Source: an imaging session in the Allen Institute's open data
# Eight familiar pictures in deep visual cortex: a few cells respond strongly, and a change prolongs their response

For an hour a mouse earned water by noticing when one well-known picture was swapped for another. Many of the excitatory cells recorded here, 375 µm down in primary visual cortex, told the pictures apart, but only one in seven responded strongly to any of the eight. An unrewarded film drove half, largely because it offered more variety. On average the best-driven cells began their response to a changed picture just as they began it to a repeat, and then kept going for longer. The mesh of fibres around them responded about twice as strongly from the start. A change raised the cells' overall activity by about a third, whereas walking doubled it.

## The circuit and the experiment

Primary visual cortex receives the eye's signals through the thalamus, chiefly in layer 4. Layers 2 and 3 pass them on to other cortical areas, and layer 5 also sends them to targets below the cortex. The recorded plane lies roughly where layer 4 meets layer 5, and the layer of any one cell is unknown.

The mouse, a 106-day-old male, made the calcium indicator GCaMP6f in its excitatory neurons. A two-photon microscope followed 226 cells at 31 frames per second. They were found by their activity, so silent cells are missing, and some may be dendrites. An "event" below is an abrupt rise in a cell's fluorescence, typically about 20%. It probably marks a burst of spikes, so event rates are far below spike rates. The microscope also recorded the neuropil, the tangle of dendrites and axons between cell bodies, whose glow pools the activity of many excitatory neurons at many depths. That glow has been subtracted from the cells' signals, which may also remove activity they share with it.

A picture appeared for 250 ms, followed by 500 ms of grey, and repeated until it changed without warning. Licking after a change earned water, and licking too early postponed the change. On 164 occasions a scheduled picture was omitted. Five minutes of grey screen came before and after the task, and ten showings of a 30-second film ended the session. The mouse had met these pictures in eight earlier sessions and omissions in only two. It caught 159 of 237 changes (67%), with a median delay of 0.41 s, and licked on 5 of 34 sham changes. Its head was fixed, but it could walk on a disc.

All measurements come from this one session. Ranges in brackets are 95% intervals within it.

## 1. Eight pictures strongly drive only a few cells

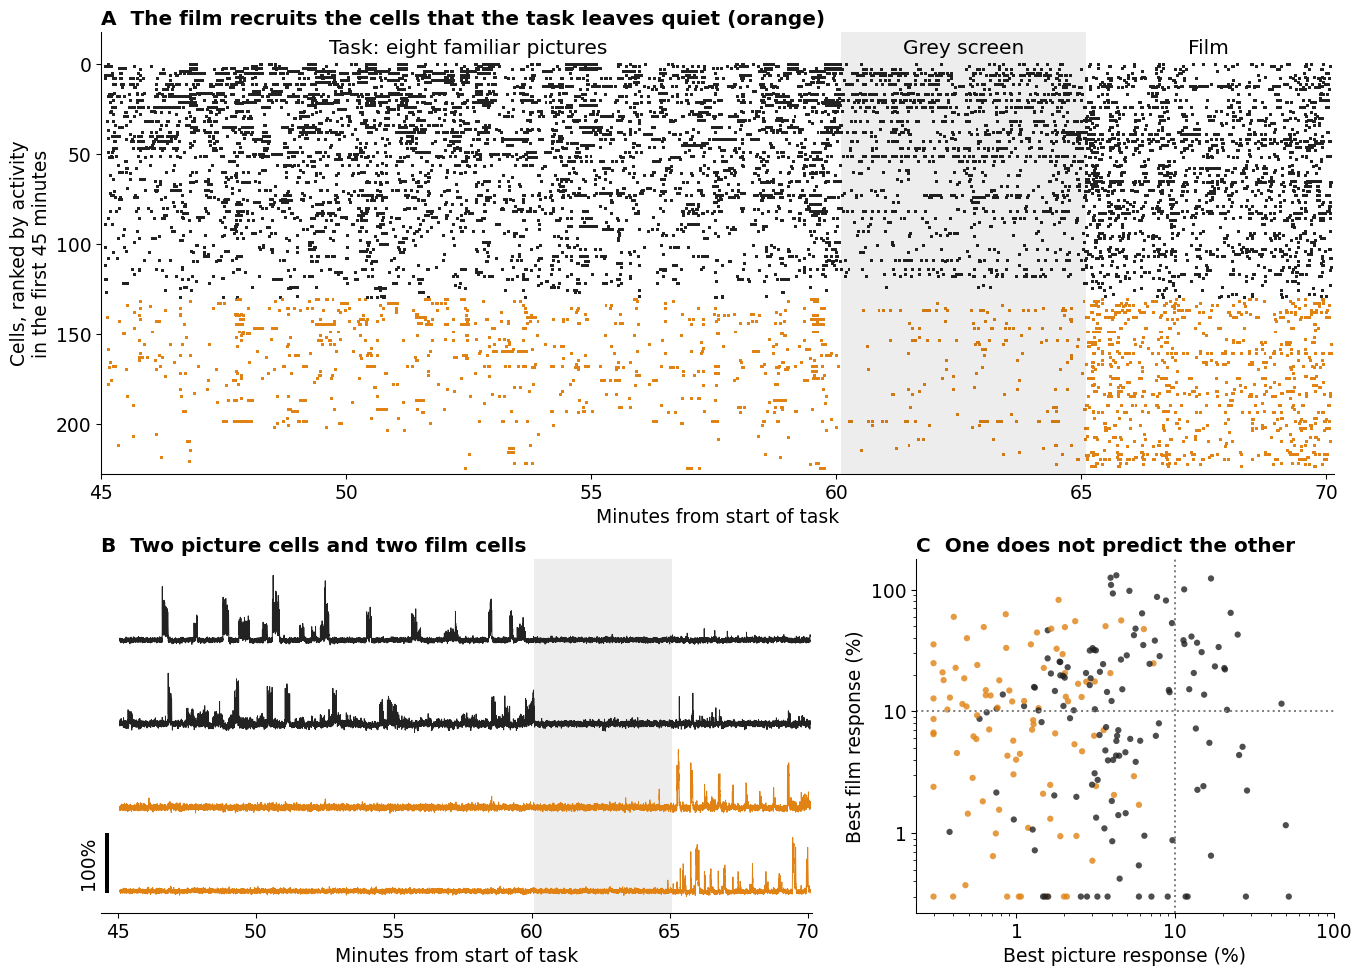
The median cell produced about 50 events in the whole hour, and the busiest tenth of the cells produced 41% of all events. Only 31 cells (14%) brightened by more than 10% on average for their best picture. The sparse activity was nevertheless specific. Of the 146 cells with at least 30 events, called active below, 134 distinguished among the pictures. The population's fluorescence identified the picture on 91% of single held-out showings, where chance is 12.5%.

The quiet cells were capable of much more. By the same 10% standard, 115 cells (51%) responded to some moment of the film. The 95 cells that had been quietest for the first 45 minutes gave 0.7 events per minute in the rest of the task, 0.4 on the grey screen and 2.0 during the film (panel A). The other 131 cells averaged about 3.2 in both late task and film. The film's extra activity thus came mainly from recruits. Running does not explain it, since the quiet cells quadrupled their rate even when the mouse stood still.

Some cells switched almost completely (panel B shows extreme cases). One gave almost no events in the task and 48 in five minutes of film. A cell's best picture response said almost nothing about its best film response (rank correlation 0.09, panel C). Eighteen cells passed the standard for both, and chance overlap would give 16.

The likeliest reason is narrow tuning: eight pictures seldom contain what a given cell needs. Eight random moments of the film drove only about 50 cells, not far above the 38 that the pictures drove in the task's last 20 minutes. Variety therefore accounts for most of the film's advantage. Motion, the absence of steady repetition, and familiarity could supply the rest. Other work with this task found that familiar pictures evoke less activity than new ones in the upper layers (eLife 2020, PMC7043888). This session had no new pictures with which to test that.

## 2. Different cells fire during the picture, just after it and late in the gap

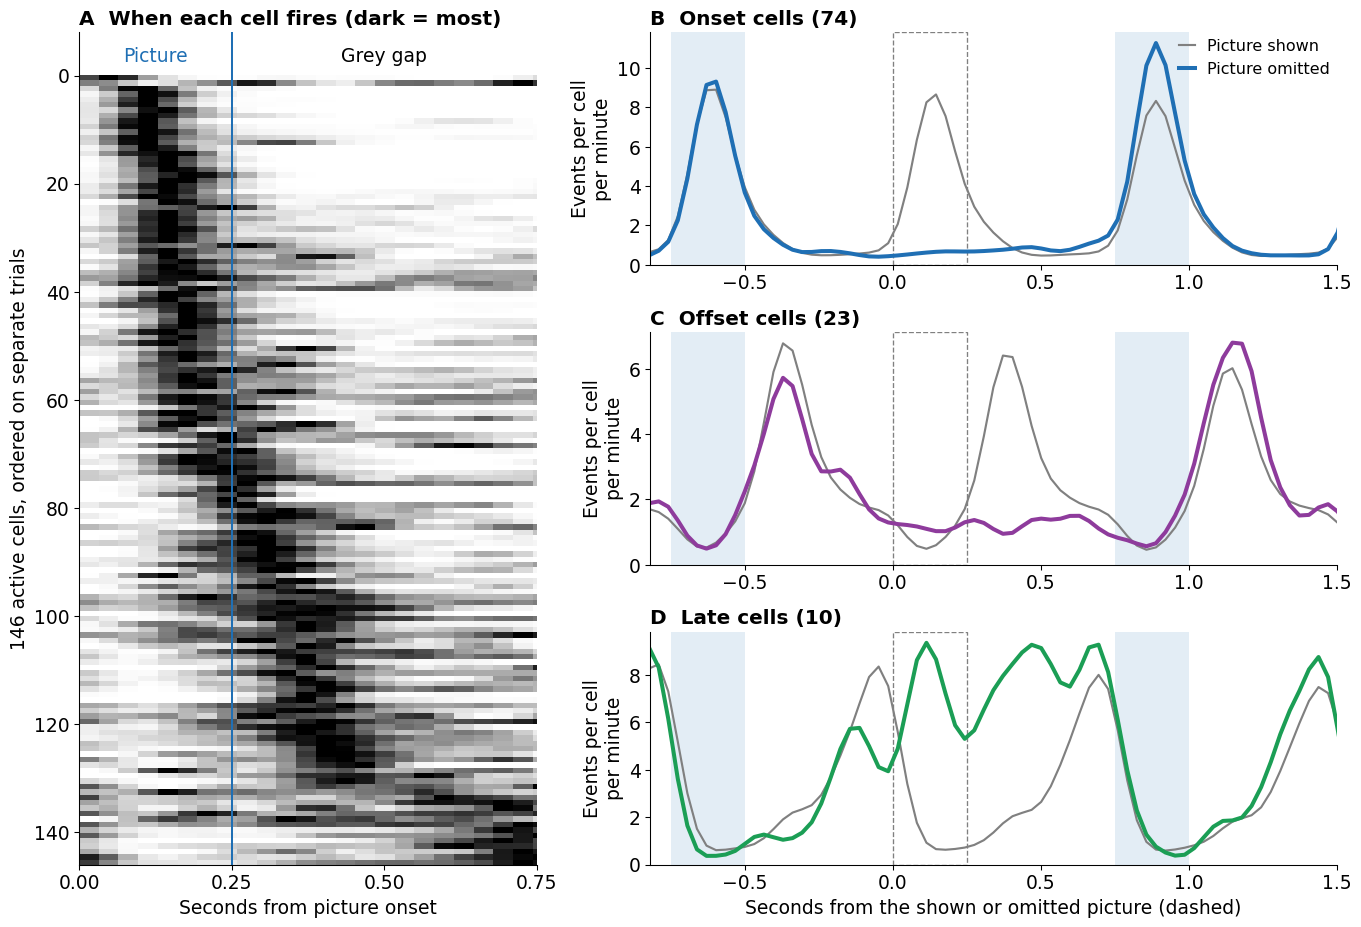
The response to the picture itself, a third of each cycle, held 55% of events. The other 45% were fresh events in the grey gap, distinct from the fading glow of earlier ones. Each cell kept to its own part of the cycle (panel A), and its share of events falling in the picture period was highly repeatable across separate trials (correlation 0.93).

The timings form a continuum, but three groups describe it well. Seventy-four onset cells peaked about 125 ms after the picture appeared. Twenty-three offset cells peaked about 125 ms after it vanished, though some could be slow responders to its arrival. Ten late cells peaked just before the next picture was due. The other 39 active cells were intermediate, mostly firing around the picture's end. The mouse braked slightly at each picture, but the same sequence appeared when it stood still.

Selectivity loosened along the sequence. A typical onset cell gave 63% of its events to one picture, while a typical offset or late cell gave 33%. Events alone identified the picture on 75% of showings during the picture, 33% in the first half of the gap and 23% in the second half. During an omission the figure was 20%, barely above shuffled data, and it fell to chance levels when cells active in the preceding cycle were left out.

These cells therefore carry a fading trace of the last picture, with no good evidence of a memory held firmly across the gap. Responses to the picture's disappearance and rebound from picture-specific inhibition would both produce such a trace.

## 3. The cells that seem to anticipate the picture are silenced by it

The late cells look like predictors, because their activity climbs towards the moment the next picture is due (panel D). Omissions suggest a simpler account. When the picture arrived, their rate dropped to 0.5 events per minute. When it failed to arrive, the rate over the same interval was 7.3. The picture thus removes about 93% of their activity. Suppression was individually significant in six of the ten, and in only eight cells overall, though it is hard to see in cells that seldom fire.

An omission added little to what these cells were already doing. They averaged 7.9 events per minute through it, against 6.8 at the end of an ordinary gap, a ratio of 1.17 (0.94 to 1.43). After the task, with no pictures left to expect, they held about 7 events per minute for five minutes and supplied 24% of all events in the field. Onset and offset cells gave no burst for the missing picture (panels B and C).

The late cells are probably spontaneously active neurons that each picture inhibits and that need about half a second to recover. Their background rate was far from constant, however. They gave only about 2 events per minute on the opening grey screen, and about the same in early omissions. In the last 20 minutes, omissions drew 12.6 and the ends of ordinary gaps about 11. Both exceed the closing grey-screen rate, so rebound or task arousal may add to recovery.

Electrical recordings in this task likewise found that visual cortical firing ramps through omissions without a response at the expected moment. They also found picture-suppressed cells to be commoner in deeper layers (Science Advances 2025, PMC12094227). In the upper layers, ramping between pictures is typical of the VIP class of inhibitory cells and rare in excitatory cells (PMC7043888). Here it appears in 4% of a deeper excitatory population.

## 4. A change doubles the neuropil's response before it affects the best-driven cells

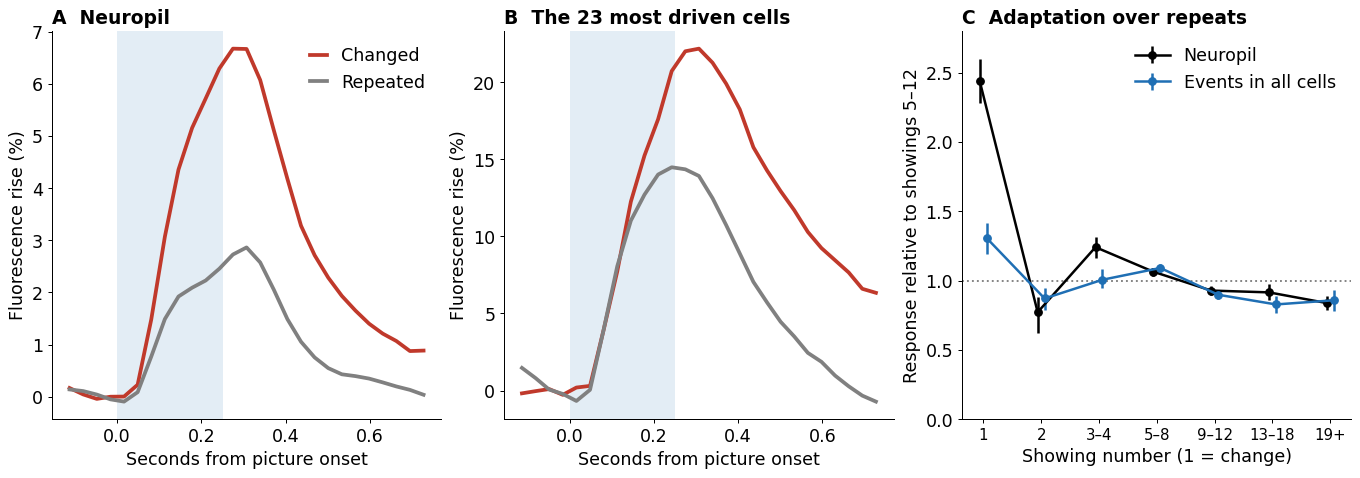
The neuropil responded 2.4 times (2.3 to 2.6) as strongly to a picture that had just changed as to its fifth to twelfth showings, at matched walking speed (panel A). The response at least roughly doubled for each of the eight pictures and across the field. It still doubled on changes the mouse missed, so licking and reward are not the cause.

The cells signalled the change more modestly. Their event count rose 1.3-fold (1.2 to 1.4), and about a dozen individually showed a clear excess of events. Timing sharpens the contrast. Between 65 and 160 ms, the neuropil's response to a change was already 2.1 times its response to a repeat. In the 23 most strongly driven cells, each shown its best picture, the ratio was 1.04 (0.96 to 1.11), and only about 1.1 with the neuropil left in. That average hides consistent differences, with single cells ranging from about 0.6 to 1.5. The responses separated afterwards, and the rise from the level just before the picture reached a ratio of 1.6 around its end (panel B). In this group, a change mainly prolongs the response.

The size of the contrast depends on the measure. Against the showing just before the change, the ratios were 1.6 for events and 3.0 for neuropil. The average fluorescence response of all cells, which includes both tiny responses and any leftover neuropil, rose 2.0-fold, or about 1.6-fold allowing for the fading glow of the previous showing. Weak, widespread activity may therefore signal change better than large events do.

One guess is that the first part of a strong response reflects direct thalamic drive that recovers within the gap. The later part, and much of the neuropil, would reflect input from other cortical cells that adapt more. The neuropil's sources cannot be separated here, so this remains untested.

## 5. Responses drop after one showing, and a pause partly restores them

Most adaptation was complete after one showing (panel C above). The second showing was especially weak after a reward, when the mouse was drinking, and responses recovered by the third or fourth. A slower decline followed. Within long runs of one picture, both cells and neuropil lost about 15% between roughly 4 and 15 seconds, at matched speed.

A single omission lengthens the gap from 0.5 to 1.25 s. The next picture then evoked 21% more events and a 26% larger neuropil response than the one before the omission. The mouse often treated that unchanged picture as a change. It licked on 40% of 97 such showings, against 10% of ordinary repeats and 3% of the omissions themselves, counting only occasions when it had not just been licking.

This fits a known proposal that the memory in this task resides in temporarily weakened synapses, so that any unusually large response signals "new" (PLoS Computational Biology 2021, PMC8480767). A pause would let the synapses recover and fool the animal. The fit is imperfect, because a small neural recovery accompanied a fourfold rise in licking. The mouse may also react to the broken rhythm.

## 6. For the cells, walking outweighs a change of picture

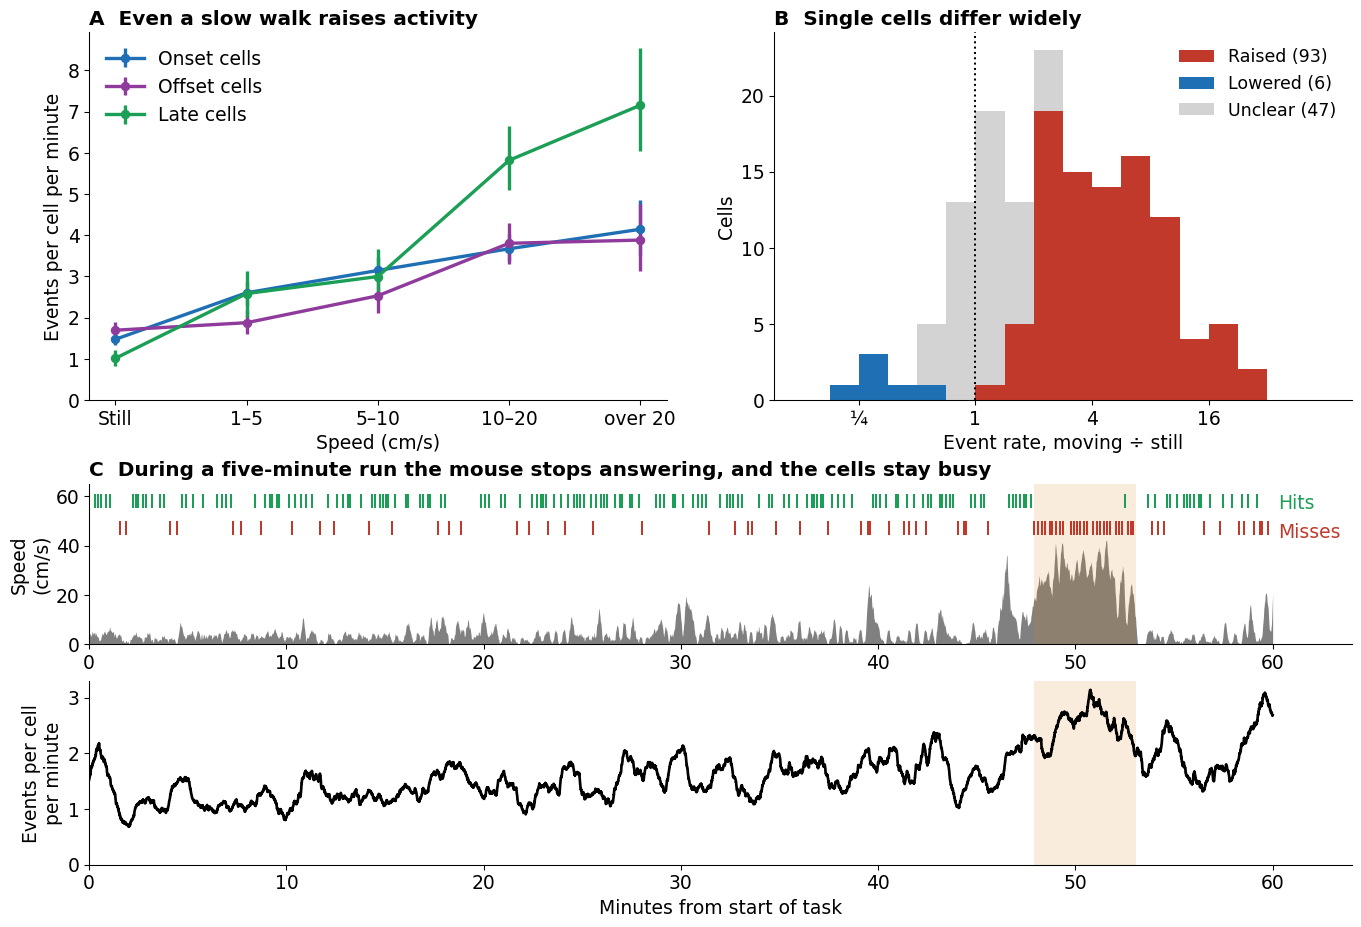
When the mouse moved faster than 5 cm/s, the cells produced 2.3 times (2.1 to 2.4) as many events as when it was still, for the same pictures and the same part of the hour. The neuropil's response grew 1.8-fold, less than it did for a change. Even a shuffle of 1 to 5 cm/s raised the population's rate from 0.9 to 1.5 events per cell per minute. The rate levelled off near 2.5 at a run. Brain movement is an unlikely cause, since the cells' resting brightness shifted by less than 0.1% and the extra activity kept each group's usual timing.

Movement significantly raised the rate of 93 of the 146 active cells (panel B). It lowered six, barely more than the four expected by chance. The middle half of the cells had gains between 1.2 and 5.9, and each cell's gain was fairly repeatable (rank correlation 0.67 across separate trials). Onset and offset cells gained about twofold and the picture-suppressed late cells about fourfold (panel A). Movement therefore amplifies the gaps as well as the pictures.

The effect depended on context. It was 1.6-fold during the film and 2.0-fold on the opening grey screen. On the closing grey screen, which included only 70 seconds of stillness, it vanished (0.8-fold). Other work has found that locomotion's effect on excitatory cells depends on visual conditions and largely disappears in darkness (eLife 2016, PMC5030095). Here two identical grey screens gave different answers, which hints at internal state. Perhaps the mouse stayed aroused through the pauses between its late bouts of fast running. No pupil record was available to separate arousal from movement.

## 7. The cortex still registers the pictures the mouse ignores

About 48 minutes into the task, the mouse ran for five minutes at an average of 28 cm/s and answered only 1 of 28 changes (panel C above). Until then it had answered 78%. The cells were more active during this lapse than before or after. Their fluorescence identified all 28 new pictures, and their events alone identified 25. Changes still evoked 1.5 times as many events as repeats and 2.2 times the neuropil response, so the lapse probably arose downstream, in the decision to act. Over the whole hour, the cells identified 95% of missed pictures and 97% of caught ones.

Missed changes actually evoked more events than caught ones, but the mouse was running faster during them. At matched speed and picture, caught changes evoked 1.2 times as many events (0.97 to 1.54) and a 1.3-fold larger neuropil response. The neuropil's early response was also 32% larger on repeats that provoked a false lick, about a quarter of a second before the lick, although the cells gave no extra events. That link was strong in the still mouse and weak in the moving one. It could reflect a sensory fluctuation that causes the lick, or a moment of arousal that causes both.

## 8. Over the hour, the neuropil's response to repeats fades

The very first picture evoked 23 events across the field and its next nine showings about 10 each. Later in the first quarter-hour the same picture evoked about 6. Surprise and arousal at the start of the task probably contributed.

From the first quarter-hour to the last, at matched speed, the neuropil's response to repeats fell by 29%, while its response to changes held steady (ratio 1.0, 0.8 to 1.2). That favours habituation over a simple loss of signal. The cells' event rate meanwhile rose by 35%. Preferences largely held, with 54 of the 74 onset cells favouring the same picture in both halves of the task.

The rise should not be read as plasticity. The imaged field slid 43 µm sideways during the task. That movement was corrected, but the focus probably shifted too. Cells that grew brighter relative to their surroundings gained 44% in event rate, while those that dimmed gained little or nothing. More than 4,600 showings thus produced no detectable overall fatigue in the cells, but drift could have hidden some, and could contribute to the neuropil's decline.

## What this patch of cortex appears to do

In this mouse, a small set of deep excitatory cells reported which picture was present, promptly and whether or not the animal responded. Others fired as it disappeared, and a few fired mainly when no picture held them down. Movement scaled all three groups. A change doubled the neuropil's response from the outset, whereas in the best-driven cells its effect was smaller and came later. These cells look better suited to saying what is on the screen than to saying that it is new. Whether that holds for this depth generally, or only for well-learned pictures, needs other animals and unfamiliar pictures.

